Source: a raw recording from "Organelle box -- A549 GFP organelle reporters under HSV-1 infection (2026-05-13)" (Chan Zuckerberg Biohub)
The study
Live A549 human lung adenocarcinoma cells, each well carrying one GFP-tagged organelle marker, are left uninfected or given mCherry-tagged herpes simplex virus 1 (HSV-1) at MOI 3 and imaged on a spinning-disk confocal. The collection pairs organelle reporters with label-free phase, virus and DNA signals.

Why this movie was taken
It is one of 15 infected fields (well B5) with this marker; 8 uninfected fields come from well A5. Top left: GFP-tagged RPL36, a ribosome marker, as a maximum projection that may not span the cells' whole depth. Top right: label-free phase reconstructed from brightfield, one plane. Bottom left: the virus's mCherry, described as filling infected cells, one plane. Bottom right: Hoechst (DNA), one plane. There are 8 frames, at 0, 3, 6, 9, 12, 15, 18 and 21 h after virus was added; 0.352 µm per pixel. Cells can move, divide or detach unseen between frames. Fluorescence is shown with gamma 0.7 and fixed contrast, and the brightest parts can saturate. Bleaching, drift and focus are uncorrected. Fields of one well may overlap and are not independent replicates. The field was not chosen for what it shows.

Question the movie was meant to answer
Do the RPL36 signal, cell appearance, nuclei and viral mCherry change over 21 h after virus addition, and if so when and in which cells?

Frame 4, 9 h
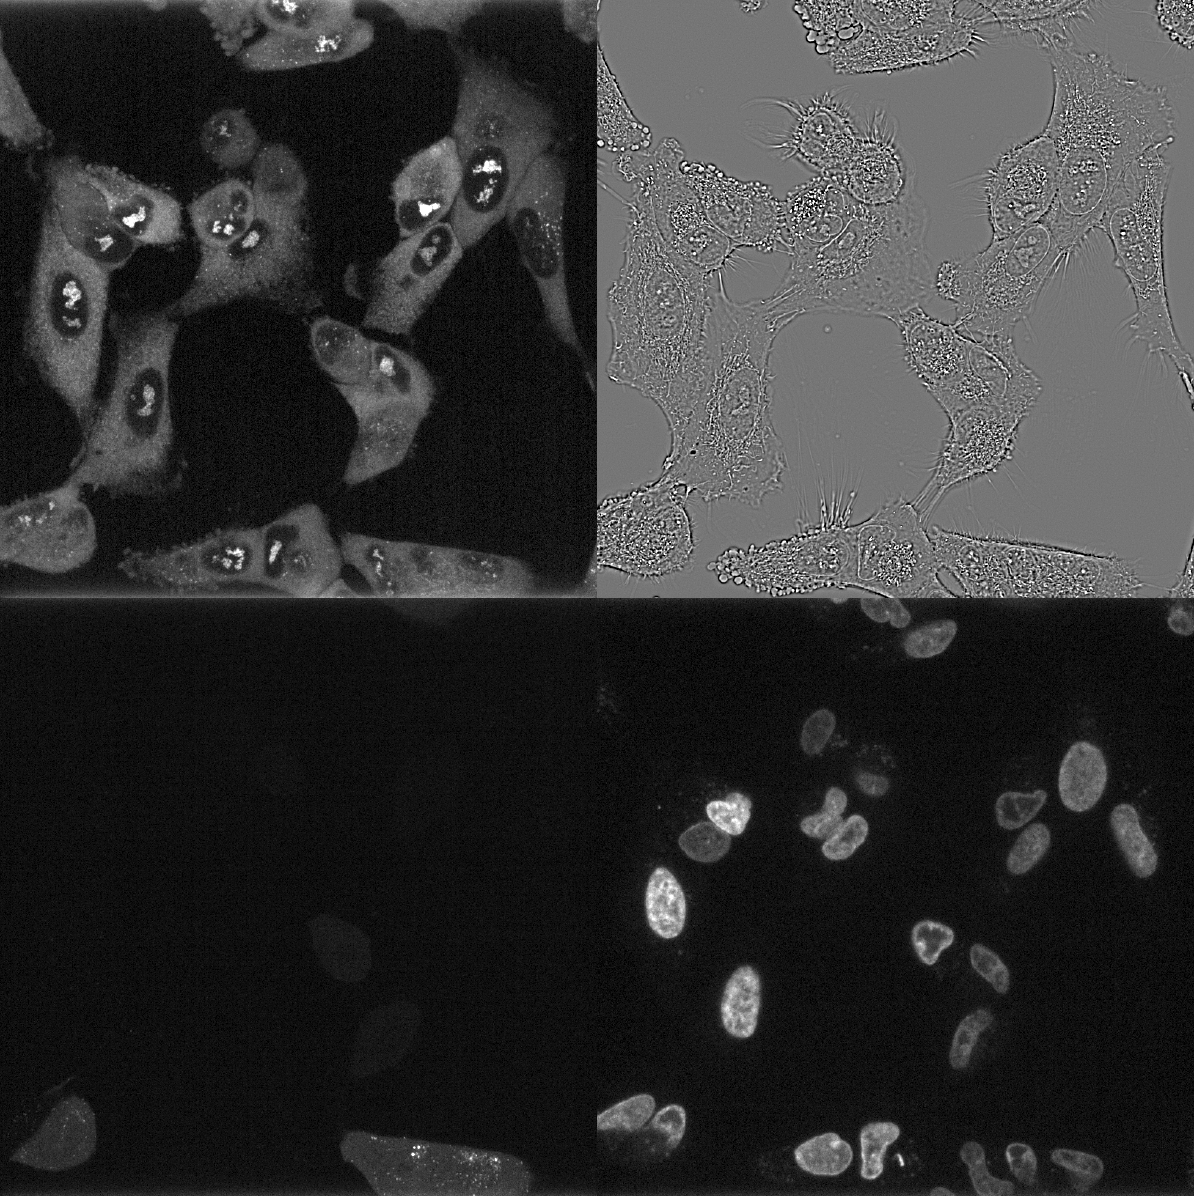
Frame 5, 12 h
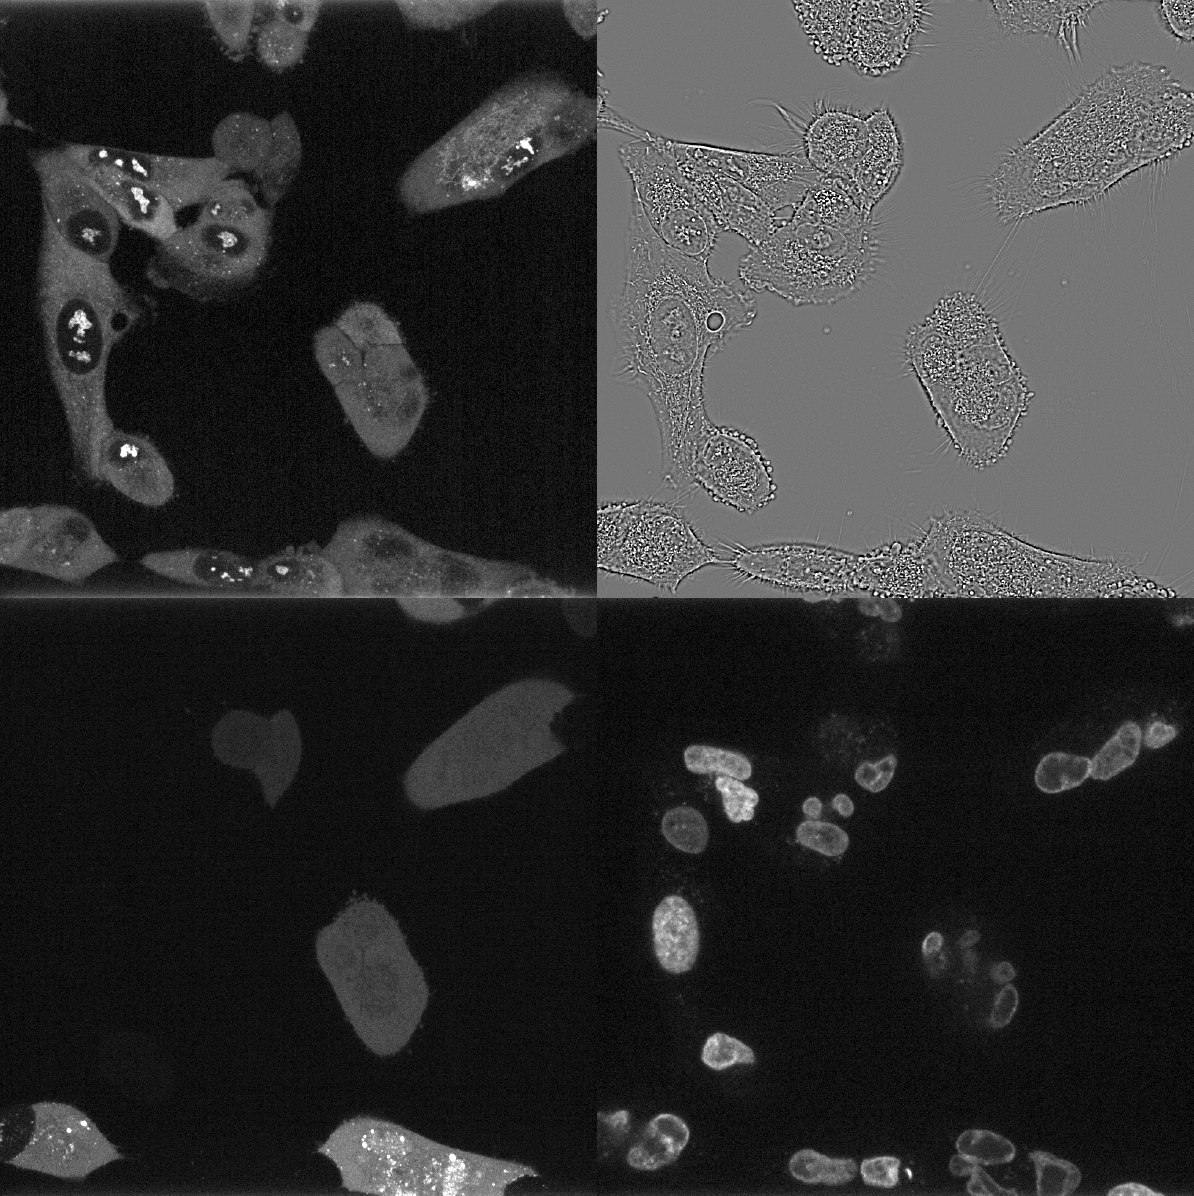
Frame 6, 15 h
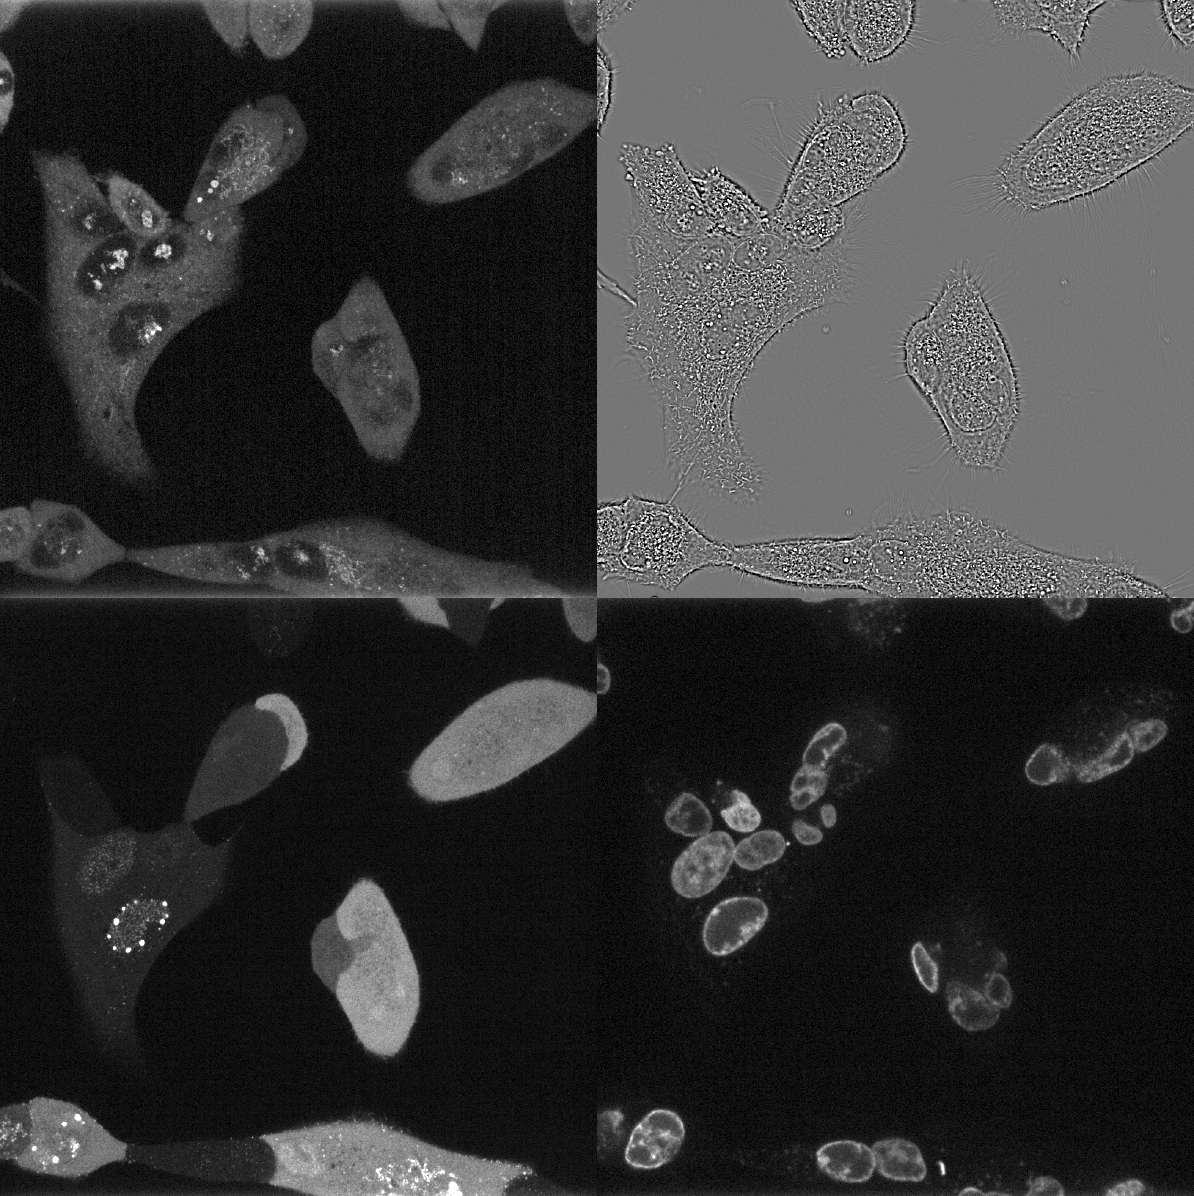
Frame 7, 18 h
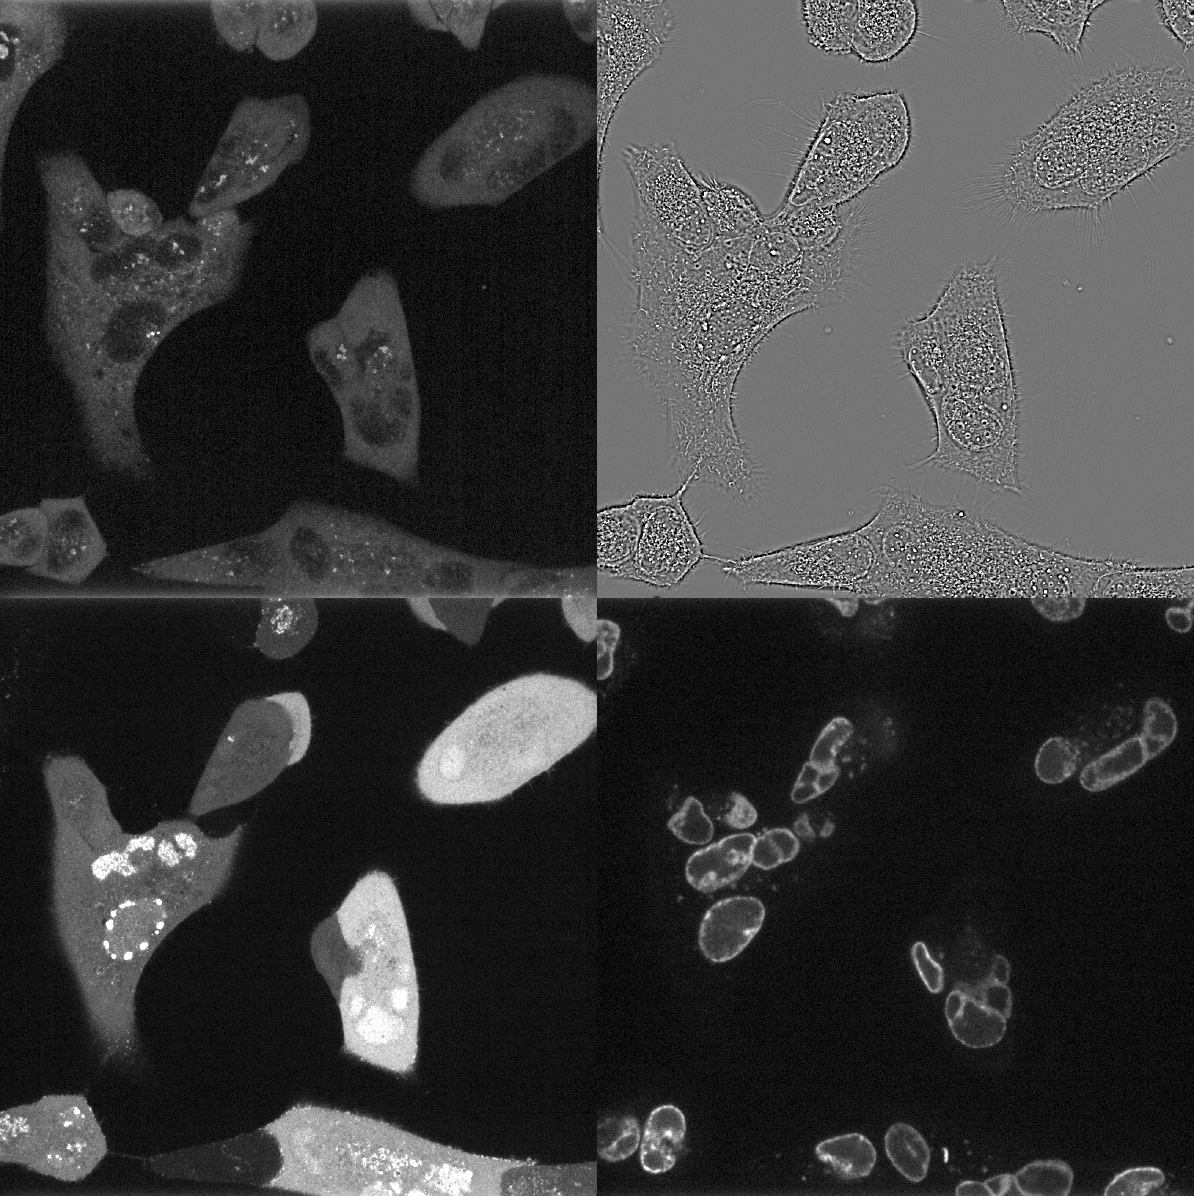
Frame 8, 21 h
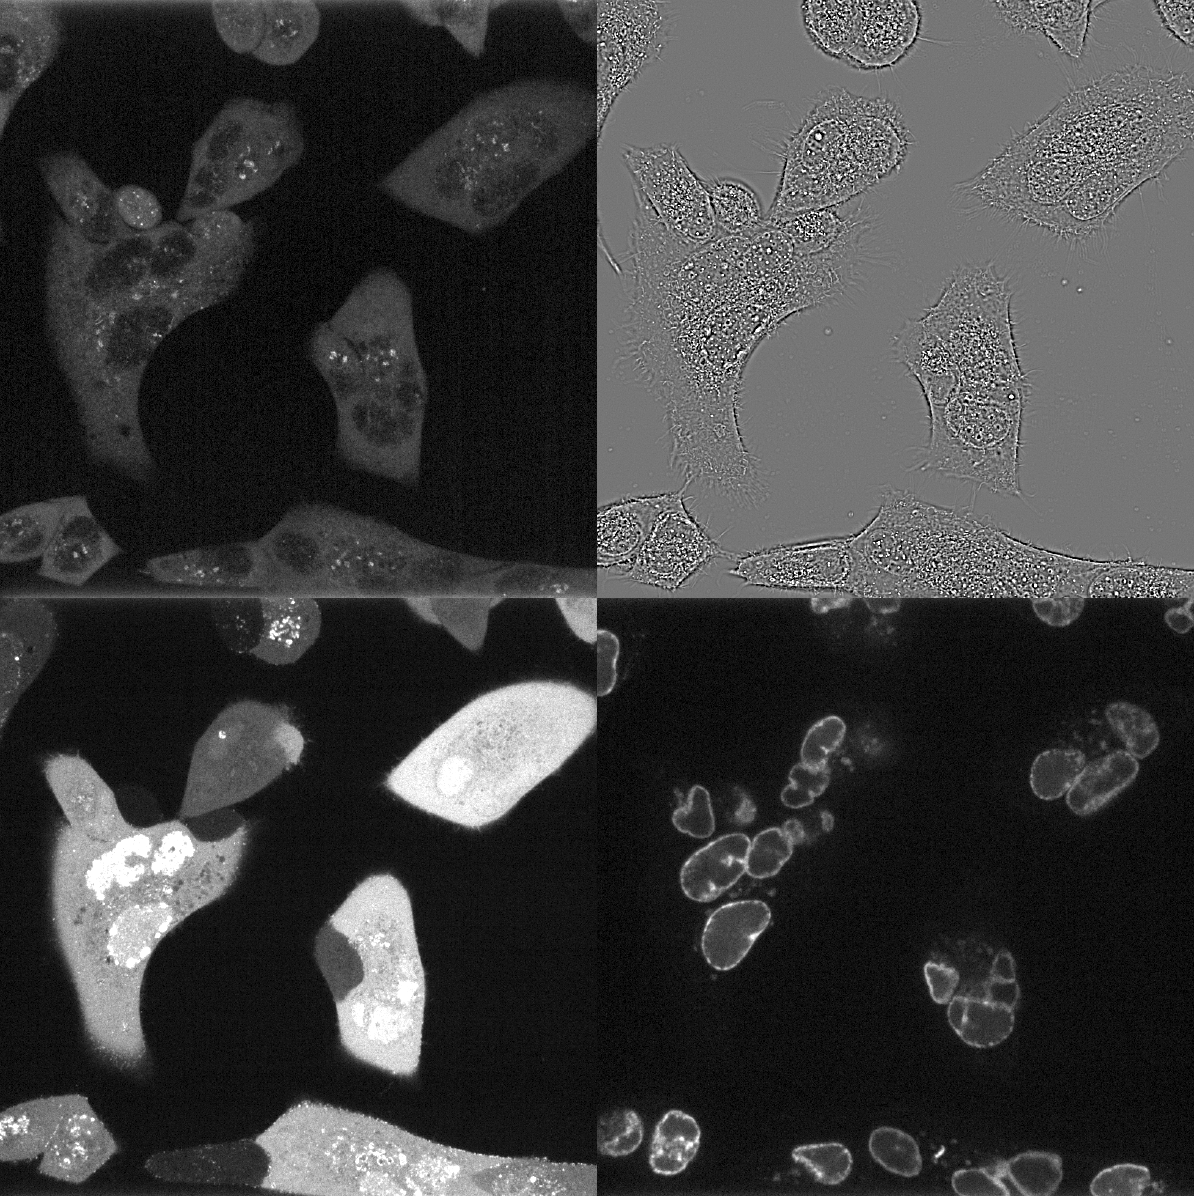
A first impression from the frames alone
Two routes of mCherry accumulation: puncta at low total signal, or high diffuse signal without puncta. Seen: lower-edge cells have bright granules at 9 h and left-sheet nuclei have bright spots at 15 h while their cytoplasm is still faint. The trio and upper-right body reach strong, smooth mCherry by 15 h without comparable spots, and gain nuclear bodies or filling mainly at 18-21 h. Spot-forming cells include both the earliest and later expressers, so time alone does not separate the classes. Inference: the same tag may partition differently because of its partners (capsid or replication proteins), the ratio of early to late expression, or cleavage that frees mCherry; a mixed virus stock is also possible. A reporter described as cell-filling would not be expected to do this.

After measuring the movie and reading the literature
Same virus tag: spotted nuclei or smooth cells
In one well of herpesvirus-infected lung cells, the virus's red tag gathered into bright dots in 16 of 66 usable nucleus views and stayed smooth in 42 (8 were in between), and overall brightness did not tell the two apart; the cause was not tested.

The limits come first. The finding's title, puncta at low signal or smooth at high signal, fails as a rule: the lower-edge granular cells had the brightest diffuse signal measured in their field at 9 and 12 h. Two discrete classes are not established either, and the test that would settle it, aligning every cell to its own onset with z-stacks, cannot be run on single slices 3 h apart.

What remains is real. In some cells mCherry gathers into brilliant grains, beads on the nuclear rim and bodies in the DNA-poor nuclear interior; in others it rises smoothly through nucleus and cytoplasm. My first count was inflated by light from bright neighbours, so I removed affected nuclei. Of 68 nucleus-frames at 9-15 h, 18 were spotted; checking these by eye removed two, leaving 16 spotted, 8 intermediate and 42 smooth of 66. Spotting was unrelated to perinuclear brightness (r=-0.06). It is clear in main and two other infected fields, weak in the third, and absent from the one uninfected field opened. All infected fields are one well, and nuclei sharing cells are not independent.

Brightness does not hide the strong spots. Artificial spots much weaker than the left sheet's brightest were recovered in the trio at 12 and 15 h and in the upper-right body at 12 h. Fainter ones were missed: at 15 h only half at amplitude 100 and 8% at 75. Fine grain in smooth cells is therefore not excluded. At 18-21 h saturation spoils the comparison. Focus may hide spots in individual cells, though Hoechst rims were sharp.

Nuclei with displaced DNA came in both forms: 8 spotted, 6 intermediate and 25 smooth of 39. In the left sheet, three nuclei that seem to share one cytoplasm differed nearly tenfold in spot value at 15 h (5.72, 0.86, 0.63), then all were bright by 18 h. Continuity of that cytoplasm is inferred from even mCherry. Against a strict two-route view, the trio's nuclei brightened later.

The cause is untested. The likeliest is ordinary virology: a capsid-protein tag, probably VP26, which forms grains and aggregates in only some nuclei and needs partners for nuclear import. Cells short of partners would look smooth until assembly began. The record does not name the tag. A mixed stock, cleaved mCherry or unseen fast stages remain possible. The nearest opened paper, PMC3432071, already classifies tagged-VP26 nuclei; what may be new is only the comparison at similar diffuse levels in live cells.

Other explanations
1. One time course seen at different stages (~30%). For: 8 intermediates, BIC also fits a skewed continuum, trio nuclei later brighten, faint grain could be missed in smooth bodies. Against: both forms share levels and displaced chromatin, and left sheet and smooth bodies cross similar levels at 1.7-2.7 v ~0.2. Fast stages within 3 h gaps are unseen.
2. Mixed stock or free mCherry from a variant (~12%). For: smooth nuclei have nuclear/perinuclear ratio near 1 (median 1.12, a check, from the uncleaned count). Against, weakly: left-sheet nuclei apparently sharing cytoplasm range 0.63-5.72, though coinfection allows that.
3. Cleavage freeing mCherry (~8%): untested.
4. Single-plane sampling (~5% for everything). mCherry is one slice, so spots above or below would be missed. Against: sharp Hoechst rims in smooth nuclei and smoothness over several frames. Not excluded cell by cell.
5. Noise or saturation: excluded only for strong spots in the trio (12, 15 h) and upper-right body (12 h); not at 18-21 h.
6. mCherry received through fusion: possible in some bodies; trio-area cells were already faintly smooth separately at 9 h.

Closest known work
Nearest: PMC3432071 (opened, passages). Tagged VP26 HSV-1; cells sorted as no nuclear VP26, single capsids, grainy, or aggregates over time, depending on tag, cell type and stage. Same: coexisting nuclear patterns. Left as new: comparison at similar diffuse level in live A549, including unequal nuclei in one sheet; not seen in the passages read.
PMC5773220 (opened, passages): mCherry-VP26 virus; says VP26 cannot enter nuclei alone. Supports mechanism only.
PMC7948757 (opened, passages): dual-tag HSV-1, great variation of stage at each time, ordered stages.
PMC12716837 (opened, passages): eYFP-VP26 nuclear capsids; cells progress at different rates.
PMC5676043 (opened, passages): single-cell HSV-1 expression with a CFP virus; no localisation classes seen.
Not opened, abstracts only: PMC2913958, PMC6570482, PMC10374626, PMC12153267.

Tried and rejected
First nuclear counts and their subset with displaced DNA were contaminated by bright neighbours; replaced by a check, which dropped nine spotted entries and, by eye, two more. Whole-cell spot score: confused by bad splits and halos late, not used for classes. Checks failed and 24 failed in part; rerun as 15, 22, 30. 'Low total signal': rejected as the defining feature. Detection limit: rejected for strong spots only. DNA displacement as separator: weak (r=0.16). Discreteness: unresolved. Each-cell onset alignment: not done because of 3 h gaps, fusion and overlap. Gamma was inverted and no averaging added; downsizing would blur, not create, spots. The mCherry is one slice, not a projection, so projection cannot explain it, but missed planes can.

